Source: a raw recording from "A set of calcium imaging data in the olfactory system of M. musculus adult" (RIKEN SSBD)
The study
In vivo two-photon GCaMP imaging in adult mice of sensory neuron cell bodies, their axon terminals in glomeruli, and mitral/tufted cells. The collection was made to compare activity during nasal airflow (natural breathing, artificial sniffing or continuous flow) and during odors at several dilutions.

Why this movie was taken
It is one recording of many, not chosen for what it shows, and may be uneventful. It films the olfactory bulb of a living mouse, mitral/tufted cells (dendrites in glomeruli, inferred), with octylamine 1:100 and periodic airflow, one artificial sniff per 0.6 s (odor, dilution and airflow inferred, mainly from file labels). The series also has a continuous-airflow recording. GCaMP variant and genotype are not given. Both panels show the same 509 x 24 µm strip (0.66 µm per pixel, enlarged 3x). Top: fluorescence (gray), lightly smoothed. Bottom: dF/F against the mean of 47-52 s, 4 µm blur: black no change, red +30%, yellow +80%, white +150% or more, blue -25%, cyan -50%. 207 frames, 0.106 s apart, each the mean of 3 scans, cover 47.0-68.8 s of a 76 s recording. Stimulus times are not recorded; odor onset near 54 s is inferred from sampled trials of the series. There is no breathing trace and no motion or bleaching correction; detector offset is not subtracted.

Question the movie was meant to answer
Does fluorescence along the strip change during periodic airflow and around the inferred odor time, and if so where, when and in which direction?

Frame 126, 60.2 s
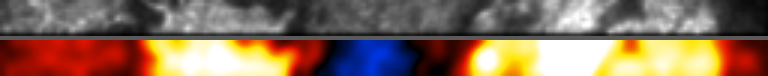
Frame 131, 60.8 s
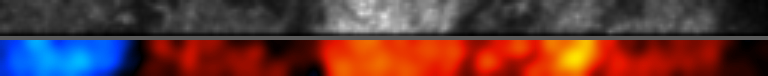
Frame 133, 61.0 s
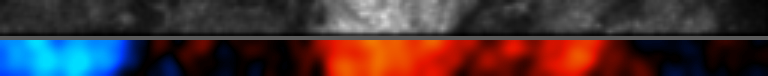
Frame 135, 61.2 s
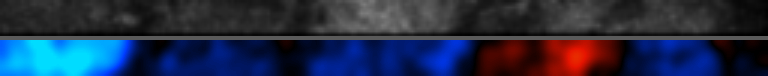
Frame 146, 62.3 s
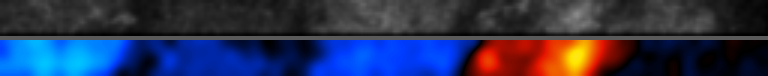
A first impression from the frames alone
A channel with reduced sniff peaks during odor fires one enlarged sniff transient as odor drive ends. Frames: peaks fall from 20-25% in air to about 10% or less during odor. The whole territory then jumps from about 10% below to 40% above its mean between 60.7 and 60.8 s, peaks near 55-60%, and is below its mean by 61.2 s. The peak falls on the airflow beat. Inference: a sniff input meeting suddenly released inhibition, perhaps with T-type calcium or other rebound conductances. A receptor off response or a pressure step from valve switching also fits. Per the notes, it recurs in the second periodic trial and is absent in continuous airflow.

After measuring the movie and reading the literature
One outsized sniff response when odor ends
In one patch of the mouse smell center, the first sniff after an odor stops gave a single brightening about 1.5 to 1.7 times the rise of a normal clean-air sniff, in both of two trials with artificial sniffs; most of that size could be a normal sniff added to a small odor-end response.

The tests that would settle the mechanism (a blank valve switch, a shifted odor-off phase, receptor-terminal imaging, local GABA block) are not in this dataset, so what follows establishes an event, not a cause.

A mid-strip patch of the bulb, probably one glomerulus's mitral/tufted dendrites (inferred), brightens with every artificial sniff of clean air. Octylamine damps this: peaks fall from 21±2% to 6±3% in the main trial and from 24±3% to 13±3% in Oca_32. As odor drive ends, one beat reaches 57% and 56%. It is the only one of 37 and of 36 peaks above 30%. Measured as trough-to-peak rise it is 1.73 and 1.55 times an air sniff. It fills that patch alone while its neighbors fall. Motion is sub-pixel, no frames repeat and the patch is not clipped. Averaging three scans per frame cannot create it. The observation is confirmed in 2 of 2 periodic trials.

The event falls one beat after the neighbors' last odor peak, so it is the first sniff without a normal odor response. It is about 30 ms ahead of the air beat, less than one frame, and later beats keep time.

Three results narrow the first reader's account. Damping does not simply lift: later sniff rises regain only about a fifth and a third of the loss. In continuous airflow the patch is excited at odor onset and then peaks as its neighbors fade, also after the last pulse, in 2 of 2 trials. And an air sniff plus that last off-phase rise adds up to about 75-86% of the event in both trials. Much of its size therefore needs no rebound. The remainder may be boost from released inhibition, or reflect that the continuous trials match this field imperfectly (odor map r=0.46, 0.64).

The best account is an odor-withdrawal response, perhaps helped by residual dilute odor, adding to a clean sniff. Against it, other odor-driven patches show no clear bump on that beat, and the sum assumes a full-size first sniff although later ones are damped. A valve pressure step is open: continuous trials lack a large offset event (0 of 2), but no blank trial exists. A receptor OFF response is also open.

OFF and rebound responses, also in glomerular regions, are known (PMC3578271), as are decrement-selective mitral/tufted cells (PMC6397952) and incomplete clearance after odor (PMC6597857). What is left is the sniff-timed form in one patch. The probable source, Iwata et al. 2017, could not be opened, so whether it plots this is unknown. This is a repeatable new case of a known kind.

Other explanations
1. Pressure or flow step from valve switching, about 0.2. For: the patch is strongly airflow-driven; its rise at continuous-flow odor onset (0.196, 0.201) is about the size of an air sniff and could itself include a flow step; patch L is undershooting and could not report one. Against: no large event at the end of odor in continuous flow (0/2); later beats stay on the clock (2/2). Not excluded without a blank valve trial.
2. Receptor-neuron OFF response or wash-out of receptor antagonism, about 0.1. Against pure antagonism: the patch rises with octylamine in continuous flow. Untested: no receptor-terminal movie of this trial.
3. Motion, focus, clipping, repeated frames, display artefact, or an irregular breath, under 0.05. Against: patch-restricted, sub-pixel shifts (under 0.1 px vertically, up to about 0.55 px horizontally), no repeated frames, no clipping in the patch, same phase in 2/2 trials.
4. Light spread from neighbors: they are falling then, so it cannot make the event, though it inflates odor-period peaks at the patch edges (main-trial core 0±3%).

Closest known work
Nearest: PMC3578271 (opened in part). Mouse bulb calcium imaging and recording: transient OFF responses in juxtaglomerular cells (3%) and glomerular regions (2%), and rebound firing after odor in 4 of 7 inhibited neurons. Same: OFF and rebound after suppression, including glomerular regions. Differs: mostly juxtaglomerular cells; the read passages do not describe artificial sniffs. Left as new: a single sniff-timed OFF event in a patch with a clean-air sniff response, in periodic but not continuous airflow, in one patch.

PMC6397952 (opened in part): some mitral/tufted cells respond to sniff-to-sniff concentration decrements. Differs: spikes, partial steps, flows equalized to limit valve artefacts.

PMC6597857 (opened in part): artificial inhalation; small transients just after odor attributed to incomplete clearance. Differs: small.

PMC11908152 (opened in part): many mitral/tufted glomeruli are excited at low and less responsive at high concentration. Differs: the read passages do not treat odor offset.

PMC3610170 (opened in part): apparent offset responses from sniff bursts in awake mice; the fixed airflow clock argues against that here.

PMC8127944 (opened in part): cites rebound after inhibition in tufted cells. PMC7335155 (opened in part): receptor antagonism, relevant to rival 2.

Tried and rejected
- Motion, repeated frames and clipping in the patch: rejected.
- Averaging, projection or excerpting: each frame is the mean of 3 scans (0.106 s), about 5.7 frames per beat. Averaging can blunt but not create a rise over several frames, and sampling did not scatter the air rises beyond 0.009-0.012. The 4 µm blur cannot span the patch. The 47-52 s baseline sets percentages, not the raw rises. The excerpt ends at 68.8 s, so later recovery is unseen.
- Airflow clock shift or double beat: rejected.
- First-draft "about two and a half times larger", "0.05-0.1 s early" and "no enlargement of the last off-peak in continuous flow": corrected by a check.
- Gray-panel +76% against decoded +57%: decoded values used for dF/F; gray values only for relative rises, with display scaling removed only by inverting gamma.
- "Absent in continuous airflow": only the large event is absent.
- Full recovery after odor: not seen.
- Residual-odor bump in other patches: not clearly seen; a slight shoulder only in the gap beside the patch in Oca_32.
- Odor end has the same beat phase in both trials, so phase dependence is untestable.

